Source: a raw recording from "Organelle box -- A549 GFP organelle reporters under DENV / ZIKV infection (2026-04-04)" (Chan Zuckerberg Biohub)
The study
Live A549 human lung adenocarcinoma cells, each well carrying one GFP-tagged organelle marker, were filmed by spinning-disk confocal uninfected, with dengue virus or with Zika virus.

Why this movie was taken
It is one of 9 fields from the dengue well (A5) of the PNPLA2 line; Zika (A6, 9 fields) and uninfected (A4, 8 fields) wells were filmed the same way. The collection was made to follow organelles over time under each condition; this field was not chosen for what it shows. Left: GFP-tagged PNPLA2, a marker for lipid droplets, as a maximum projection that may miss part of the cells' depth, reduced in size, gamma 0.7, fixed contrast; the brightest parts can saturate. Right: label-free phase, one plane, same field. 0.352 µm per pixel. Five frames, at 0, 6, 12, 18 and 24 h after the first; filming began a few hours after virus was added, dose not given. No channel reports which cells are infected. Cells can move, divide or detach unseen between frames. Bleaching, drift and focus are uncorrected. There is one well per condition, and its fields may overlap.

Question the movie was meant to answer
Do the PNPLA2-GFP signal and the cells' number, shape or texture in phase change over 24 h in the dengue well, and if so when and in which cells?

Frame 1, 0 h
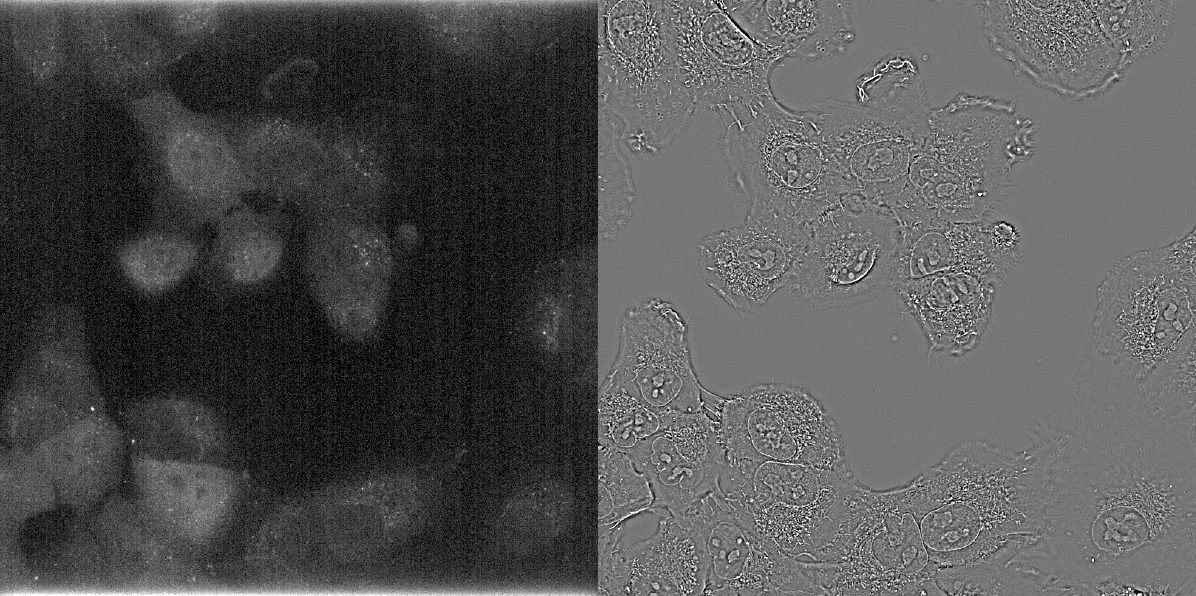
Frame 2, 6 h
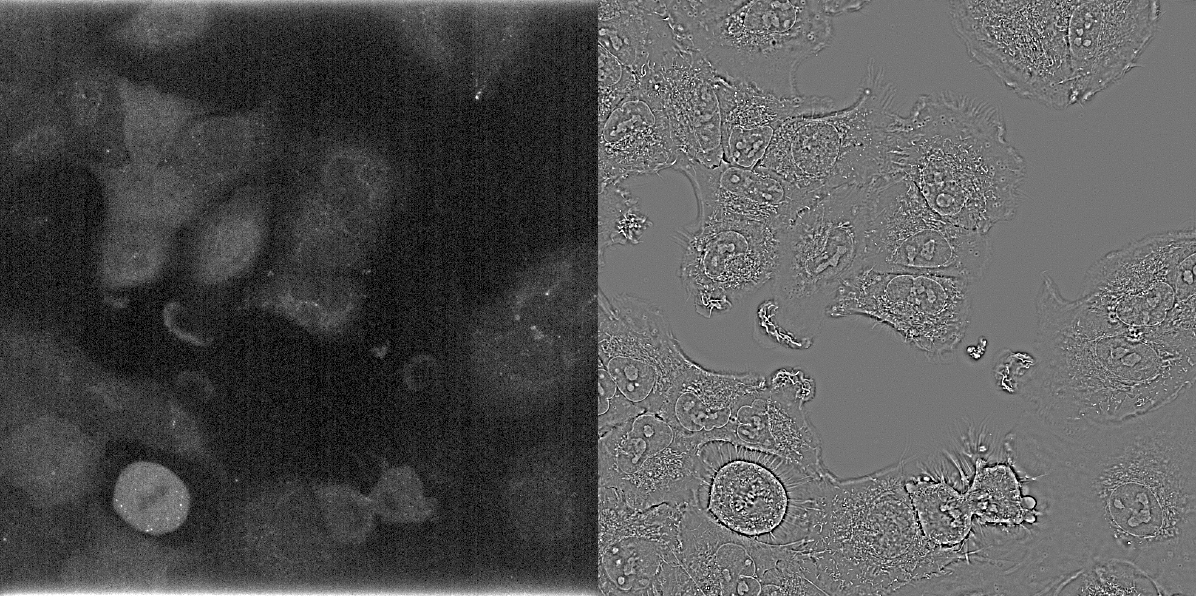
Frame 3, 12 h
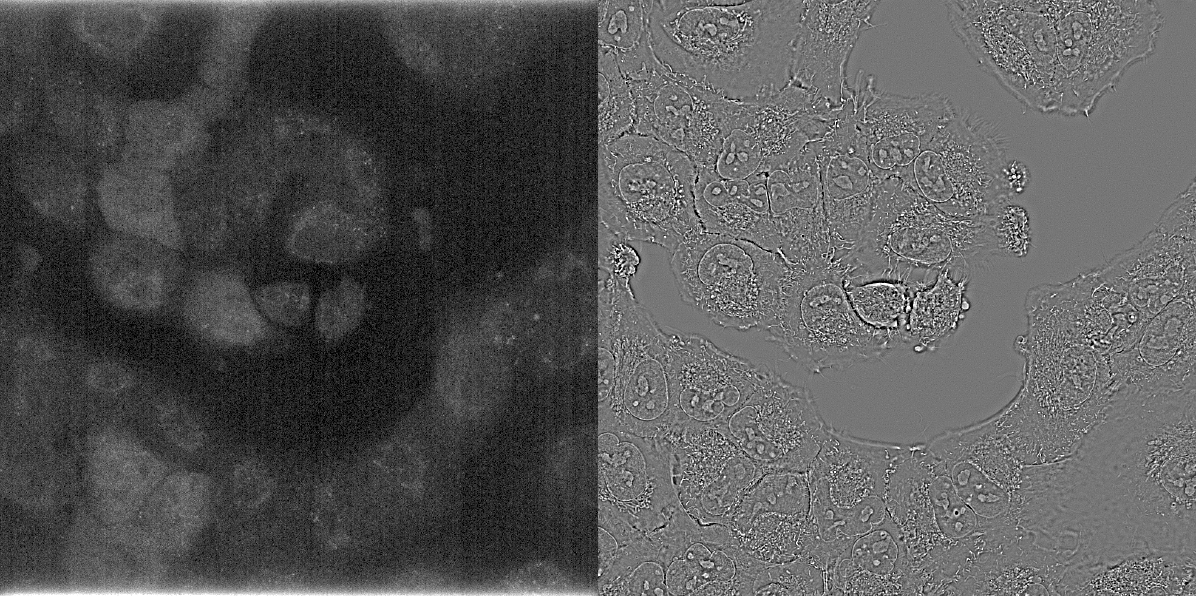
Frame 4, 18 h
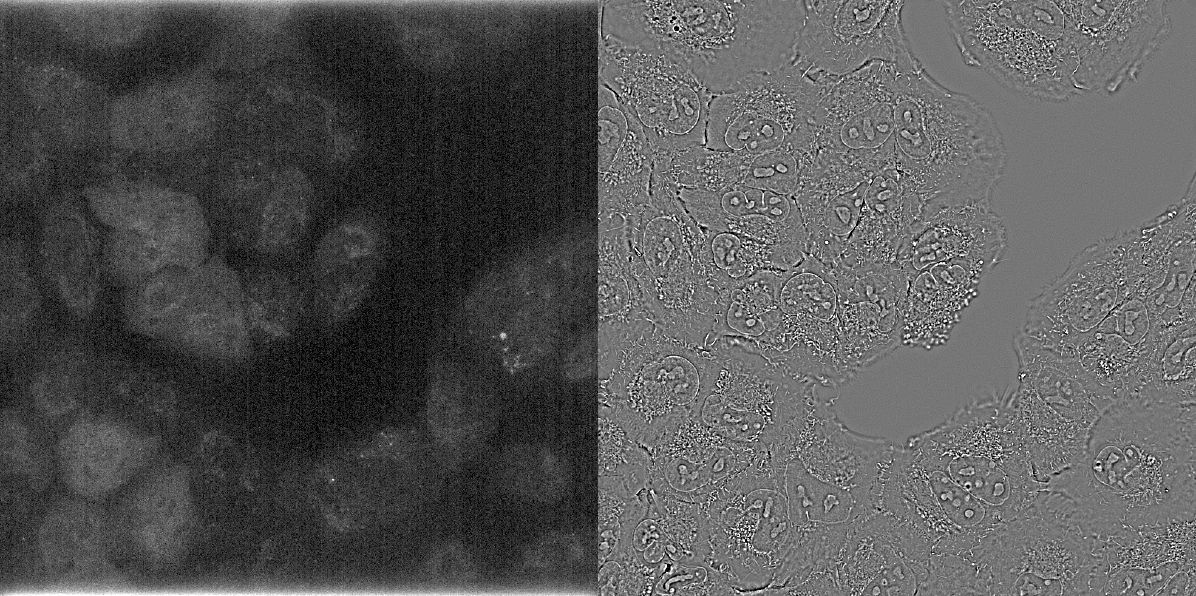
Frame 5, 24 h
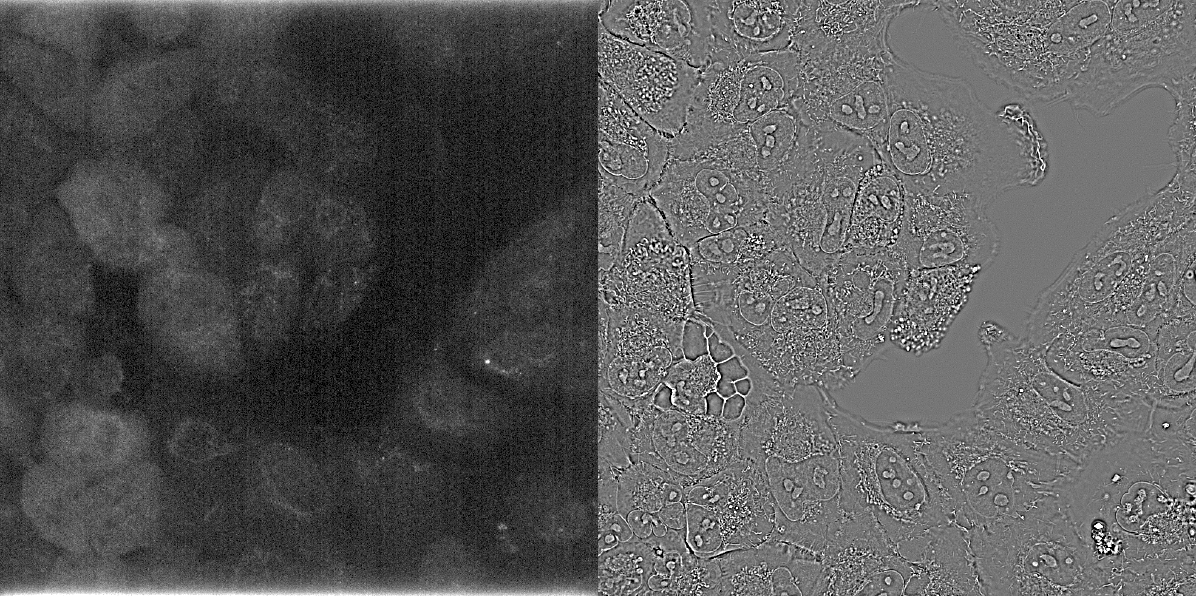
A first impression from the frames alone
A small cell body ringed by foam-like clear compartments that exclude the lipase. Seen: at 24 h, but not at 18 h, thin-walled polygonal compartments about 5-13 µm across pack around a body only about 10 µm wide. Lipase haze fills the body and falls almost to open-ground level in the compartments. Inference: these are either vacuoles spanning nearly the full cell depth (swollen ER, macropinosomes or endosomes) or spaces between tethers left by a contracting cell. The lipase exclusion makes large lipid droplets unlikely, because PNPLA2 would be expected on their rims. The notes report similar foamy cells in other infected fields and in neither uninfected field compared. Massive vacuolation is known for Zika but is less expected for dengue.

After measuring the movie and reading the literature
Foam-like clear compartments beside one dengue-well cell
One cell in a dengue-treated lung cell culture was flanked at 24 h, but not at 18 h, by a foam of large clear compartments with little lipase label; the one Zika field opened had a similar cell and three uninfected fields had none, too few to say that virus causes it.

What is missing comes first: nothing here shows whether this cell is infected, whether the compartments lie inside it, or what membrane bounds them. Those tests need antigen staining, depth and dyes, and cannot be run on these files.

What is seen is one cell in one frame. At 24 h, between the upper island and the lower sheet, a body with nucleoli and granular cytoplasm is flanked by about eight or nine smooth compartments, none present at 18 h. Those cleanly segmented are 6-12 µm across and convex. The body is about 14 x 20 µm, larger than first described. Lipase signal is 61 in the body and 31-40 in five of five cleaner compartments; open ground is 28-34 and thin cytoplasm 39-40. One of the five therefore equals thin cytoplasm, and three lower/left compartments read 43-54, perhaps from bright neighbours. Phase texture inside resembles thin cytoplasm more than open ground. Exclusion is clear only relative to the body.

Shared walls, outward bulges and a darker inner wall edge favour fluid under pressure, so I put vacuoles in a stressed or dying cell at about 55%. Medium-filled pockets between retracting cells (25%) and packed blisters (17%) remain open; a striped gap opened beside the foam. Retraction elsewhere in this movie leaves straight fibres and concave edges instead. Giant lipid droplets are unlikely. Maximum projection cannot make the single-plane phase network, though six-hour sampling hides its onset.

The one Zika field opened has a similar cell at 24 h; a second dengue field has only a doubtful one; three uninfected fields have none. That is 2 of 3 infected fields against 0 of 3, p = 0.2, or 1 of 2 against 0 of 3 without the field chosen for its foam. One well per condition makes it weaker still. A strict search agreed, but its cut-off was post hoc; one step looser, uninfected fields gave three false hits against two in the main foam. Other detectors failed.

The nearest opened paper reports Zika vacuolization in myoblasts; reviews and neural-progenitor work agree. Dengue exposure vacuolates blood mononuclear cells, and a drug vacuolates A549 cells without virus (abstract). No paper for this dataset was found. What remains new is small: one foam-like A549 cell in a dengue well, cause unknown. Blind counts over all 26 fields with antigen staining would settle whether it matters.

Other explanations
1) Medium-filled pockets between a contracting cell and its neighbours, divided by tethers or sheets (about 25%). For: a striped gap opened beside the foam; GFP in compartments is near gap level (33.9). Against: retraction seen elsewhere in this movie gives straight fibres and concave edges; compartment phase texture (SD 12.8-31.3) exceeds open ground (6.1). Not excluded.
2) Packed plasma-membrane blebs or blisters of a dying cell (about 17%). For: peripheral, bulging, fast. Against: body keeps GFP and granules. Not separable from vacuoles here.
3) Giant lipid droplets (about 2%). Against: no PNPLA2 rim, dark rather than bright inside the wall. The tag is not shown to label every droplet.
4) Imaging, projection or reconstruction artefact (about 1%). Against: local, sharp in phase, matching GFP shadow, second example in another well.

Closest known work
Nearest opened: PMC7508361 (passages read): Zika in human myoblasts, strong vacuolization with a paraptosis-like effect by EM at 48 h. Same: large-scale vacuolation in a flavivirus culture. Differs: Zika, other cell, EM, infection shown.
PMC8121593 (passages read): dengue exposure of whole blood; vacuolated mononuclear cells 82.5% vs 24.1% mock at 24 h, tied to TNF-alpha in the abstract. Same virus; other cell, Giemsa stain.
PMC6971992 (passages read): review; Zika makes extensive ER-derived vacuoles with paraptosis-like death.
PMC9555206 (passages read): Zika in neural progenitors, more vacuoles at 72 h.
PMC5470047, Monel et al. 2017: could not be opened; known only through the above.
PMC9267113 (abstract only): drug-induced macropinosome vacuolation in A549 without virus.
PMC9640912 (word search only): no match for vacuoles, swelling, A549 or cell death.
Left as new: one live-imaged A549 cell in a dengue well with foam-like peripheral compartments low in tagged PNPLA2, infection untested.

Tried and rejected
Two threshold detectors found one or none of the visible compartments; their negatives were discarded. The first ray-cast version found only the Zika foam and missed the main one. Looser settings filled with nuclei, fibres and granules. At 14 rays, infected fields had 97-163 hits at 24 h against 26-41 in uninfected ones; these are mostly not compartments as far as inspected, so they were not used as evidence. The strict version is used with its post hoc cut-off and low sensitivity stated. Open-edge phase control failed. Junction angles, contour curvature and total cell numbers were not measured. I dropped the earlier claims that exclusion holds in all compartments and that the virus link is suggested by the counts.

